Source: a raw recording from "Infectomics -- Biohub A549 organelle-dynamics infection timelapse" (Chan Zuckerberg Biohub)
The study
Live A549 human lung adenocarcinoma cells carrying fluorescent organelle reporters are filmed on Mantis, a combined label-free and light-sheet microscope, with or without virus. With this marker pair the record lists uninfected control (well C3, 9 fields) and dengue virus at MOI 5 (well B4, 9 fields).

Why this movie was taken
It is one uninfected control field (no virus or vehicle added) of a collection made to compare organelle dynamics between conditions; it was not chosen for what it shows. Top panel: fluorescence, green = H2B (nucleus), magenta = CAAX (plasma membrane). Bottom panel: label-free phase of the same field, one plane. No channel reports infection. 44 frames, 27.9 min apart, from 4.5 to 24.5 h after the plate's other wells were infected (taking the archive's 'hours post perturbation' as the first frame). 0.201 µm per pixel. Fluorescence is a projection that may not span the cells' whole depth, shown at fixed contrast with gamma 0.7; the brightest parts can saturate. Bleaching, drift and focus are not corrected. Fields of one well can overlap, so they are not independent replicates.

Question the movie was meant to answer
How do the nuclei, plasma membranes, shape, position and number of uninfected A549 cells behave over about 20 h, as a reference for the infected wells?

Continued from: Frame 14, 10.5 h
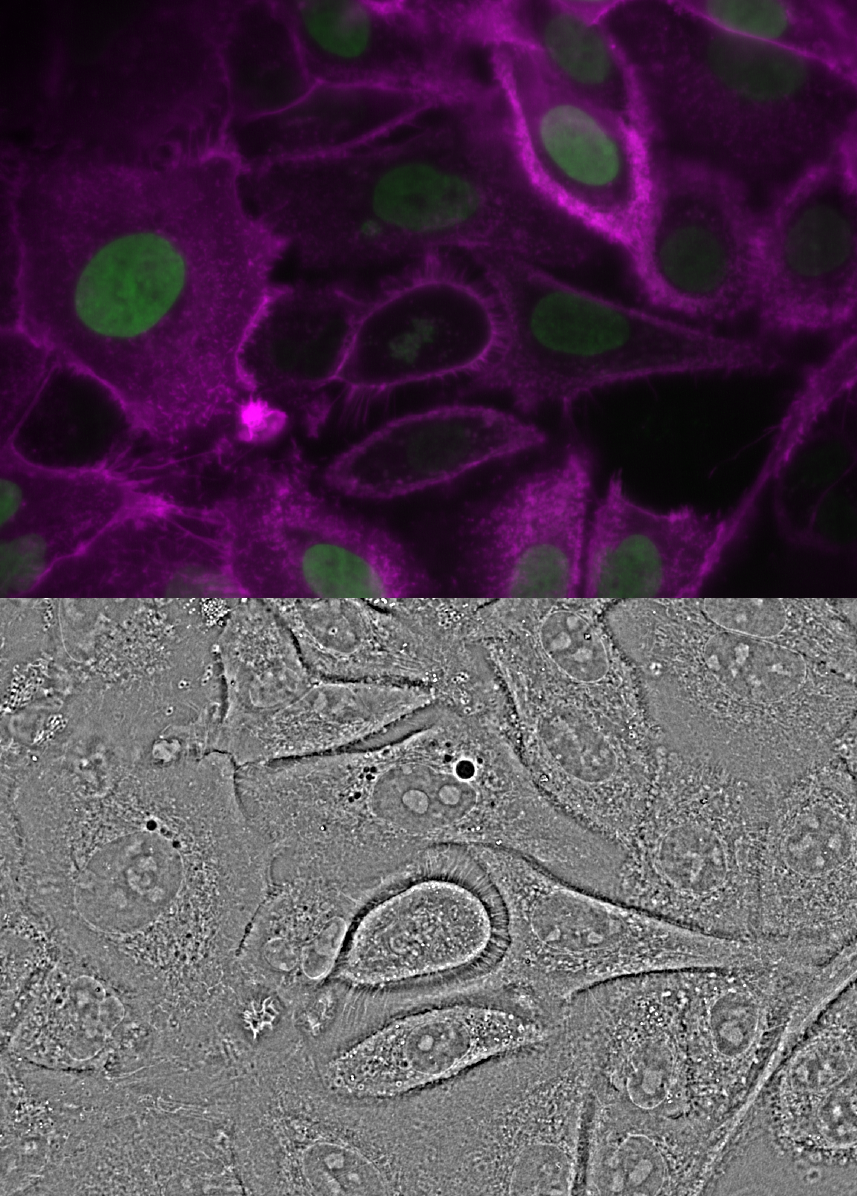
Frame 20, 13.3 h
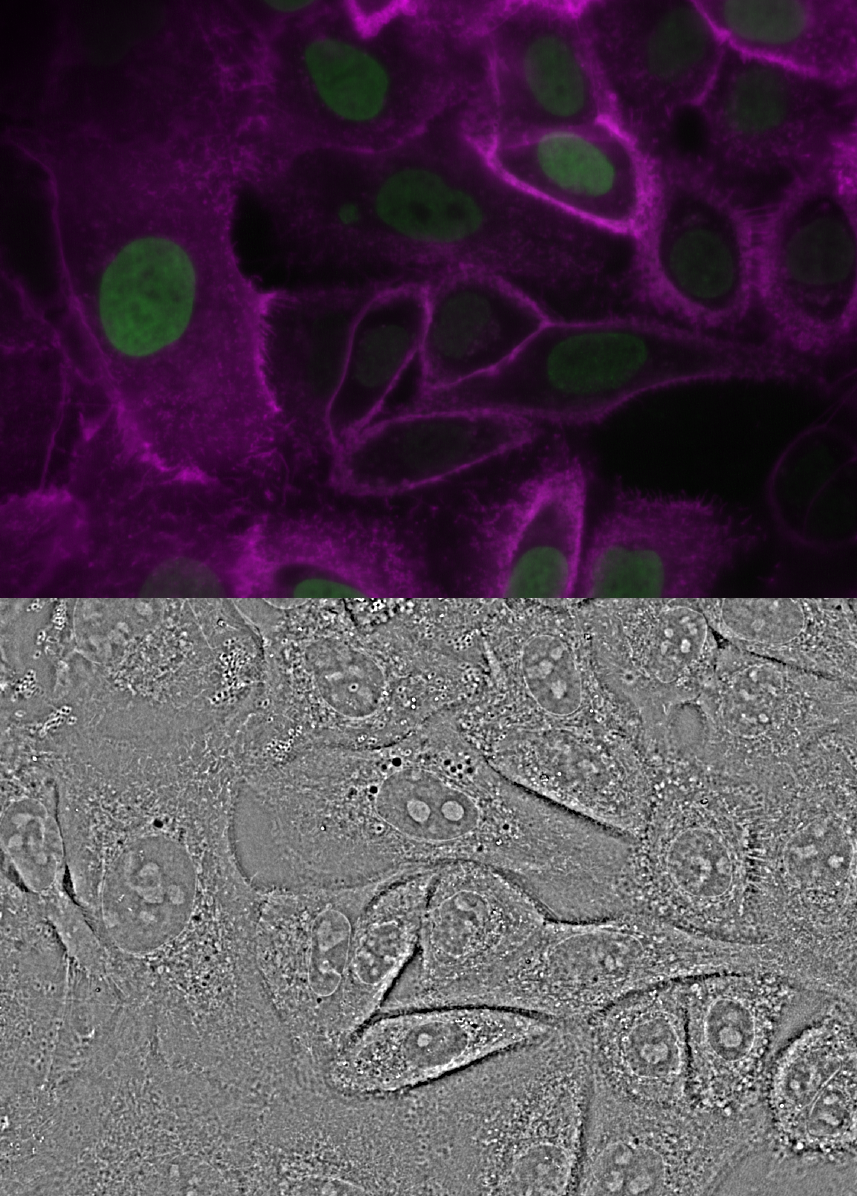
The sheet keeps proliferating. The mitotic cell beside the earlier daughter has divided: two rounded daughters stand apart at 11.0 h, flatten within about half an hour, and by 13.3 h are polygonal cells sharing CAAX-lined borders, with nucleoli re-formed. A fifth division follows at the upper right. That cell, still spread at 11.9 h, is a sphere with bar-like H2B inside a halo of retraction fibres at 12.4 h, fitting metaphase; by 13.3 h two interphase nuclei lie in respreading cells.

The large left-hand cell has lost its CAAX-rich knob by 11.0 h, probably by resorption, and holds a fringed margin against the earlier faint-nucleus daughter, while extending downward. Above that contact, a crescent of bare substrate reopens between the large cell and the bilobed cell's smooth lamella, growing from virtually nothing at 10.5 h to about 75 µm² by 13.3 h; phase there is as featureless as the original opening. The edges probably pull back locally, so closure was not stable. The bilobed cell's large refractile droplet disappears after 11.5 h, by fragmentation, release or leaving focus, while its micronucleus persists.

The spindle cell has left the reporter-poor pair, which remains alive-looking in phase. The lower-left sisters have left view, leaving their cytokinesis unresolved. No death is visible.

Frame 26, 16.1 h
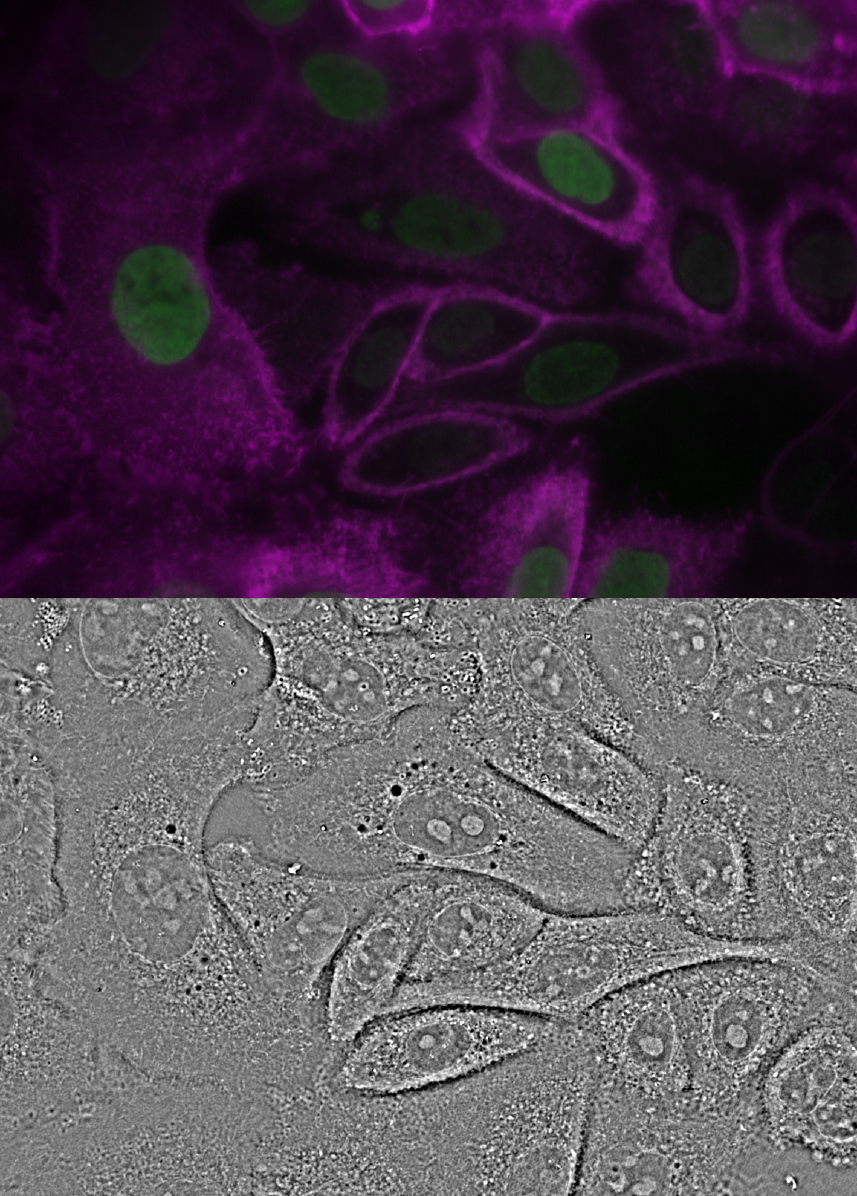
The sheet shifts from division to rearrangement: no new mitosis or death is visible over these 2.8 h. The large left-hand cell polarises toward the right-hand faint-nucleus daughter, which lies between it and the polygonal pair. Its lower front advances, turning a nearly vertical margin oblique, and its nucleus moves about 3 µm forward until it nearly meets the edge, consistent with migration rather than protrusion alone. A CAAX-rich tuft at the lower tip grows from 15.2 to 15.7 h and is gone by 16.1 h, probably another short-lived ruffle.

The bare crescent above narrows from about 75 to 50 µm², largely because the granular cytoplasm of that dim daughter edges up into it from below, visible in phase although its CAAX signal is weak. The bilobed cell keeps its thin lamella toward the same space while its own nucleus moves about 5 µm the opposite way, so the cell is stretching rather than simply migrating leftward. Its micronucleus persists.

The reporter-poor pair flattens, their shared border fading in phase while nuclei and nucleoli stay clear, favouring healthy spreading. Two cells to their upper right withdraw bridging fringes, so contacts loosen even in this crowded sheet.

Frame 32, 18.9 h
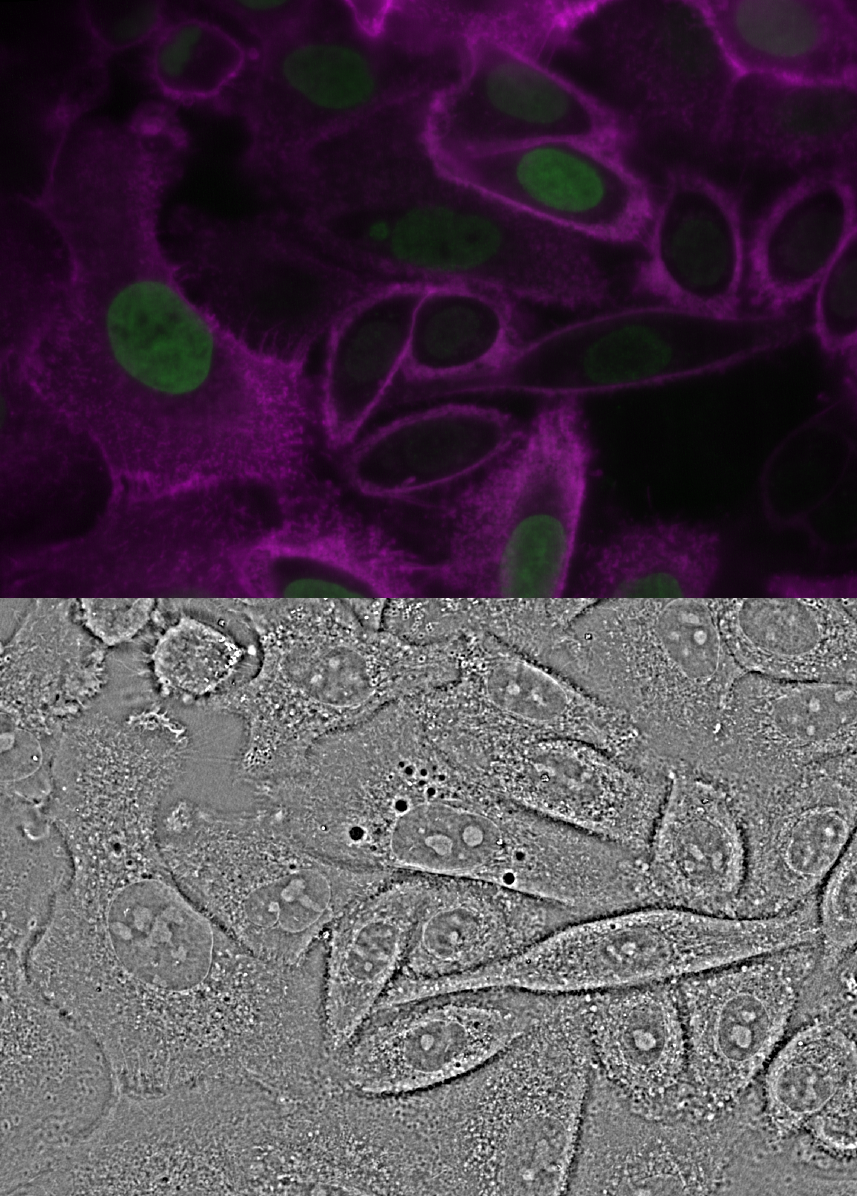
The sheet resumes dividing, so the previous mitosis-free interval was only a pause. At the right edge, the cell that had just withdrawn its bridging fringes rounds with condensed H2B by 17.1 h, blebs above retraction fibres at 17.5 h, then flattens as two neighbouring cells with interphase nuclei; the lost contact was perhaps partly premitotic retraction. At the upper left, the broad cell with the very faint nucleus becomes a fibre-tethered sphere by 18.5 h and a rounded pair by 18.9 h. Compact H2B in one of the pair fits late mitosis, though abscission cannot be judged.

The large left-hand cell's upper gap widens before that rounding, from about 30 µm² at 17.1 h to 200 µm² at 18.0 h, so local retraction probably began it; loss of the mitotic neighbour's footprint then opens more space above. The large cell answers with CAAX-rich ruffles there, while its nucleus moves about 7 µm toward its lower side.

The weakly labelled cell beneath the gap, with its own nucleus and nucleoli in phase, is the right-hand daughter of the 8.2 h division; it spreads into the gap from below. The elongated cell slides away from the polygonal pair and narrows into a spindle. The micronucleus and reporter-poor pair persist; no death is visible.

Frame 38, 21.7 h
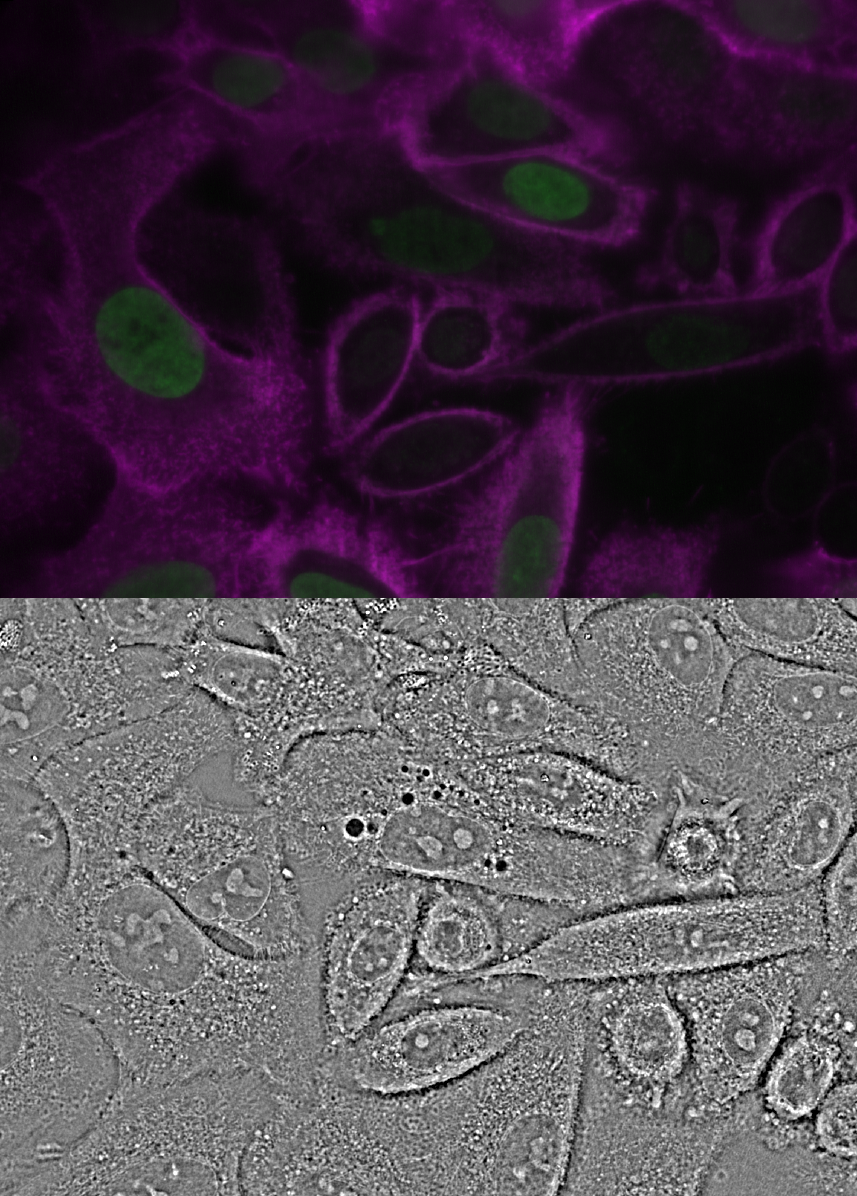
Several small cells are losing spread area, and one may be the first to die in this control sheet. The polygonal, faint-nucleus cell above the spindle contracts from about 19.4 h; by 21.7 h it is a small, granular body on spiky membrane remnants. Its dim H2B nucleus stays smooth and even while shrinking from about 70 µm² at 20.8 h to 33 µm² at 21.7 h, without chromosome-like condensation. Earlier mitotic cells rounded within a frame or so, so this two-hour shrinkage argues against mitosis and favours apoptosis or stressed detachment, although no fragmentation is seen. The right-hand daughter of the 11.0 h pair also rounds, its nucleus falling from about 75 to 40 µm² over the interval, while the spindle and membrane-bright nuclei do not shrink in this way. One of the reporter-poor pair and a right-edge cell become rounder and more granular, perhaps from crowding or imaging stress.

The upper-left division appears complete: its H2B-positive daughter has an interphase nucleus in a flattened cell by 19.8 h, then moves inward and narrows.

The large cell and its neighbours shrink the upper gap to about 40 µm² by 19.4 h, and it stays near that size. The right-hand daughter of the 8.2 h division slides toward the large nucleus, its lower margin becoming sharp in phase as a narrow CAAX-poor slit opens, suggesting local loss of contact or partial overlap.

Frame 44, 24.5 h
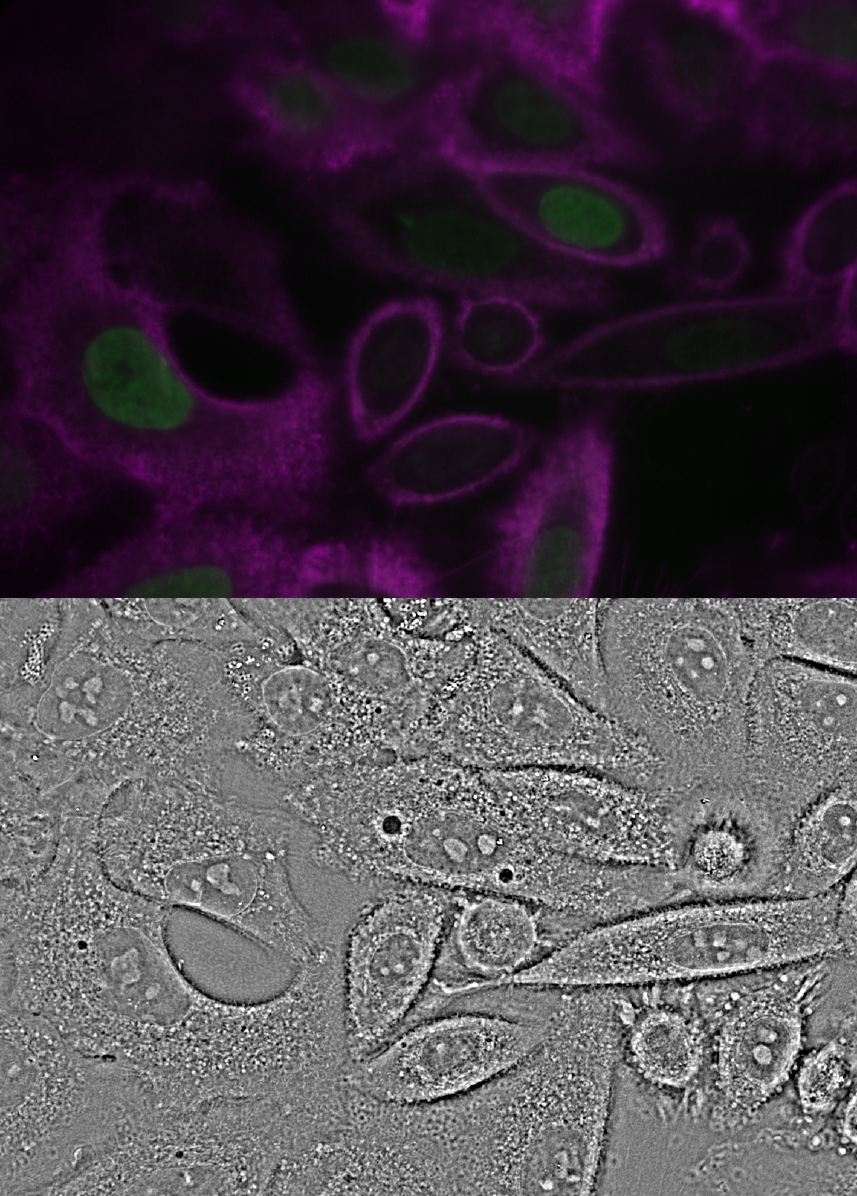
The control sheet ends by losing contacts and spread area, not by dividing: no new daughter pair appears. The slit between the large left-hand cell and the right-hand daughter of the 8.2 h division widens from about 27 µm² at 22.6 h to 220 µm² at 24.5 h, a smooth, lens-shaped bare patch. Its taut, concave margins suggest actomyosin tension separating the cells around remaining end attachments, which weakens my overlap alternative. The large nucleus flattens, then indents beside the hole, its projected area falling about a tenth, probably under the same stress. Meanwhile the large cell's upper taper withdraws, and the weakly labelled daughter spreads into that space.

The shrunken cell above the spindle has not recovered or divided after about five hours; it is now a small, spiky sphere. Its H2B fades to background by 22.6 h while neighbouring nuclei stay labelled, so bleaching alone does not explain it: chromatin is being lost, or the cell is lifting out of the illuminated depth. Either supports death or detachment over mitosis, although no fragmentation is visible. The right-hand daughter of the 11.0 h pair draws in its CAAX folds to a nearly round outline by 24.0 h, and its nucleus is down to about 25-30 µm²; this gradual shrinkage favours stress or early death over mitotic entry. The right-edge cell contracts too, its nuclear outline shrinking amid granules. The reporter-poor pair retracts onto spiky fibres, so shrinkage and rounding alone are not dengue-specific. The micronucleus ends as a compact body at the nuclear margin, now brighter in H2B than its nucleus.

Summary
The A549 sheet behaves as a loosely coupled epithelium: cells adhere, crawl and contract individually, and gaps reflect the balance of lamellipodial spreading, probable actomyosin tension and mitotic rounding. The large left-hand cell shows this best. It retracts to a taut arc by 5.9 h and sends out ruffles from 6.4 h; the opening beside it peaks near 610 µm² at 6.8 h, is virtually closed by 9.6–10.5 h, then partly reopens from 11.5 h and again at 17.5–18.0 h. The cell polarises by 16.1 h. The faintest-nucleus cell instead crawls about 50 µm between 5.9 and 8.7 h and then divides. Seven cells enter mitosis: at about 6.4, 8.2, 9.2, 10.5, 12.4, 17.1 and 18.5 h. They round up within a frame or so on CAAX-positive retraction fibres; six yield daughters that respread, while the first cell's cytokinesis stays unresolved. After 19.4 h the balance shifts. Several small cells shrink and become granular, no new division appears, and a lens-shaped hole grows from about 27 to 220 µm² between 22.6 and 24.5 h. By 24.5 h one cell is a spiky sphere without detectable H2B, probably dying or detaching. Both reporters dim, mostly before 13.3 h, when mean H2B signal is about an eighth and CAAX a third of the start, probably largely by bleaching.

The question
Partly answered. Uninfected nuclei mostly stay smooth interphase ovals with clear nucleoli, apart from mitosis, some folded or lobed nuclei, one of them with a probable micronucleus, one nucleus indented late, and two or more that shrink late. Membranes ruffle, retract and re-form contacts within one or two frames (5.0–9.2 h); cells migrate individually (5.9–8.7 h, 16.1 h). Division adds cells (6.4–13.3 h, 17.1–19.8 h), but entry and exit at the edges prevent a true count. Rounding and shrinkage, including nuclear shrinkage, occur without virus (19.4–24.5 h), so neither alone indicates dengue. One field gives no rates, and dim reporters hide some cells and chromatin states; the weakly labelled daughter of the 8.2 h division could be followed only in phase. Reporter loss cannot be read biologically without correcting for bleaching, and no infected field was compared.

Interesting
1. The H2B-positive body beside the bilobed nucleus persists and changes position around it (9.2, 16.1 h). Its peak H2B relative to the nucleus rises from about 1.1-fold at 10.5–13.3 h to about 2.4-fold at 22.6–24.5 h, when it is a compact body at the nuclear margin. It is probably a micronucleus from an earlier missegregation whose chromatin has compacted; confidence is moderate for identity, low for compaction, since focus and bleaching also matter. Micronuclear envelopes often rupture irreversibly in other cells (PMC8080619); Lamin B1, centromere and cGAS staining would test identity and envelope integrity.

2. The late hole has smooth, concave margins, and the large nucleus indents beside it (24.5 h), losing about a tenth of its projected area. Contractile tension may tear contacts and deform the nucleus; confidence is moderate for tension, low for its transmission to the nucleus. Myosin inhibition, laser cutting and traction microscopy would test this.

3. Late shrinkage affects several small or weakly labelled cells, including the reporter-poor pair and the right-hand daughter of the 11.0 h pair, whose nucleus falls from about 75 to 25 µm², while broad neighbours stay spread. Crowding, light exposure or medium depletion could cause it; I am confident of the shrinkage, not of its cause or of death, and mitotic entry is unlikely. Unilluminated fields, fresh medium, and caspase-3/7 and membrane-integrity dyes would separate these.

